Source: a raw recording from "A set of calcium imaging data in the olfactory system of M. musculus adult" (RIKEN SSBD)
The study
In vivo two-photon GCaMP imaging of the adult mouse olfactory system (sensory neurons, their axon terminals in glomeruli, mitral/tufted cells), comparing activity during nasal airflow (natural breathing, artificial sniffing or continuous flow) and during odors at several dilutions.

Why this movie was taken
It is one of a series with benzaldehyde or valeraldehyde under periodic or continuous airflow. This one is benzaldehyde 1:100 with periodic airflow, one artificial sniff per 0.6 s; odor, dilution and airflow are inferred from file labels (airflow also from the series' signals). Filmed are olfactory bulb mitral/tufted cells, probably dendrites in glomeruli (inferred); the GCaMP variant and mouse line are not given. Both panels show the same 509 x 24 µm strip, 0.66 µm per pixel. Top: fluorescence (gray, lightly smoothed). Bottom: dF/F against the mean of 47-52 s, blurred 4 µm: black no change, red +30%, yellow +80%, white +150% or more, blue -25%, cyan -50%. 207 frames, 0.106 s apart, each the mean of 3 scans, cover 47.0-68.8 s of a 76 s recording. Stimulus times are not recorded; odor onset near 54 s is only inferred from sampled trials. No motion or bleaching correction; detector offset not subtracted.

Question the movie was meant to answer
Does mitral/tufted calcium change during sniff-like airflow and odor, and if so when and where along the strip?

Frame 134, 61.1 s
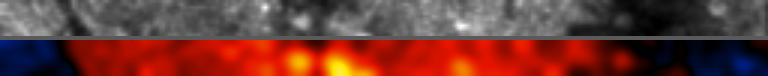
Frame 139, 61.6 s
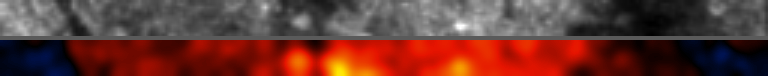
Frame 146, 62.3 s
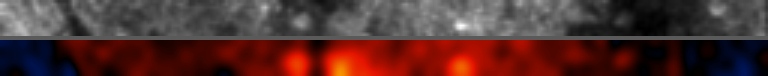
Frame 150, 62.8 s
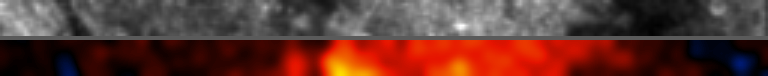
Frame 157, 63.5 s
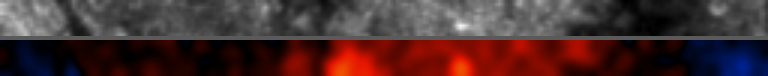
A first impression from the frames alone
One region keeps a raised calcium floor after odor, with sniff swings of the pre-odor size on top. Seen: the neighbour returns almost to baseline by about 63 s, while the centre stays near +17–20% and creeps to +24%. Its swings stay near ±7%, similar to before odor. The notes report a raised floor without a rhythm in continuous-airflow trials. A tonic offset has therefore been added without changing the gain of the sniff response. Residual odor that still followed the sniffs would be expected to enlarge the swings. Inference: persistent depolarization, prolonged glutamate release or altered local excitability in one glomerulus. Saturation, baseline drift and odor lingering in mucus are alternatives.

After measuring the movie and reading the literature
One brain patch stays raised after an odor
In six recordings of one strip of a mouse's smell center, one patch kept a raised calcium level for several seconds after an odor ended while the patch to its left mostly came back down, but the patch's response to each sniff stayed at its earlier size in only one of four sniff-like recordings.

First, the limits. The tests that would name a cause (odor at the nose, sensory-axon or glutamate imaging, blockers, odor-free trials) cannot be run on these files, and all six movies show one strip, so the count is of trials, not glomeruli or animals.

After benzaldehyde the centre falls from about +61% to +22-26% and stays there to the end, while the left neighbour, which responded almost as strongly, clears with a time constant near 1 s to a few percent. Even the lowest point of each sniff is raised, from -8% to +16-18%, and the gray panel agrees. A raised centre appears in 6 of 6 movies. The slow creep does not belong to it; other regions rise as much.

The sniff swing in this movie is close to its earlier size (7.4, then 8.3%, sinking to 6.5%). That holds in only 1 of 4 periodic movies. In the second benzaldehyde movie it starts unchanged and halves. In both valeraldehyde movies the centre dips nearly to baseline and rebounds with swings three- to four-fold larger, so most of its raised mean is rhythm, with troughs at +12-15%. In this movie other regions lose swing, so constancy in the centre could be loss plus gain. The claim of an added offset with unchanged gain therefore does not generalise.

The level also appears without any sniff rhythm in 2 of 2 continuous-airflow movies. Timing gives weaker help. Relative to the edge, the centre lags more during odor and less afterwards, but in benzaldehyde movies the edge itself changes and the result depends on the assumed pump frequency.

Could processing have made this? The color blur is 4 µm and the regions over 100 µm wide; three-scan averaging cannot hold a level for seconds. The unsubtracted offset changes the percentage (22-26 in color, 34-38 in gray), not its presence. The movie ends at 68.8 s, so the duration is a minimum. Focus change is not fully excluded: fine structure changed more in the centre (r 0.907) than at left (0.983).

Lingering odor or slow sensory neurons lead; persistent bulb activity is second. Carry-over into the next file is seen in 2 of 4 pairs and absent in 2. The nearest paper I opened, PMC8059884, already reports glutamate signals on mitral/tufted dendrites that return slowly after odor. What may be new is only the odor-dependent sniff swing, and residual odor could explain it. The likely source paper could not be read.

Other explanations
1. Odor held in mucus or slow sensory-neuron response (about 55%). For: regional; map follows odor map; level without rhythm under continuous flow, and enlarged sniff swings after valeraldehyde, the pattern the first reader expected from residual odor. Against: benzaldehyde floor flat for about 6 s instead of decaying; valeraldehyde dips first and then rebounds. Test missing: odor measurement, sensory-axon imaging.
2. Persistent depolarisation, glutamate release or excitability (about 35%). For: flat benzaldehyde floor; spots at x about 340 and 460 px hold +39 to +48%. Against: no input or voltage data. Carry-over into the next file is mixed: the next baseline resembles the previous post-odor map more than the previous baseline in 2 of 4 successive pairs (0.969 vs 0.867; 0.725 vs 0.561), not in the other 2 (0.924 vs 0.927; -0.038 vs 0.513); trial order is unknown.
3. Optical change (motion, focus, brightness; about 7%). Explains the field-wide creep, and drift reaches 0.5 px in one continuous movie. Does not readily explain a raised centre in 6 of 6 beside a lower neighbour.
4. Slow GCaMP decay (about 3%): neighbour tau about 1 s. Indicator saturation: excluded, the centre goes higher during odor.

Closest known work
PMC8059884 (opened at passages) is the nearest paper opened: glutamate signals on mitral/tufted dendrites include prolonged increases returning slowly to baseline after odor offset, and tonic signals without respiratory coupling. Differs: glutamate rather than calcium, and no comparison of airflow swings before and after odor in the passages read. Left as possibly new: the odor-dependent size of the airflow swing on the raised level.
PMC3761593, Patterson et al. 2013, odor afterimage (not in the open collection; title only).
Matsumoto et al. 2009, odor-induced persistent discharge of mitral cells (not opened; title only).
PMC7378796 (opened at passages): sniff-locking, no post-odor floor in the passages read.
PMC4585128 (opened at passages): minutes-long reduction of later odor responses; not a raised floor.
PMC3578271 (opened at passages): transient OFF responses in juxtaglomerular cells; a lead for the valeraldehyde rebound.

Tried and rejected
General "offset without gain change": fails in 3 of 4 periodic movies. Centre-specific creep: rejected.
Phase test, narrowed: relative to the edge, centre phase was 45 deg before, 80 during, 27 after odor. The after value also differs from before [20-34 vs 42-49], so it is not a plain return. The edge itself weakens and shifts in the benzaldehyde movies, and against a fixed clock the odor shift depends on the assumed frequency: +26 deg at 1.665 Hz, none at 1.677 Hz. It is therefore weak evidence there. In the valeraldehyde movies, where edge amplitude is steady, phase goes 24-28, 57, then 9-13 deg.
Loss of swing elsewhere is not general: the edge is unchanged in both valeraldehyde movies.
Right patch: +47 to +53% during valeraldehyde, then about -30% after, so after-responses can also be negative.
Not used: absolute brightness between movies (contrast seems scaled per movie); exponential fits that failed for valeraldehyde and one continuous movie; map correlations of odor-period valeraldehyde swings (colour scale clips at 150%). A check failed (missing module).

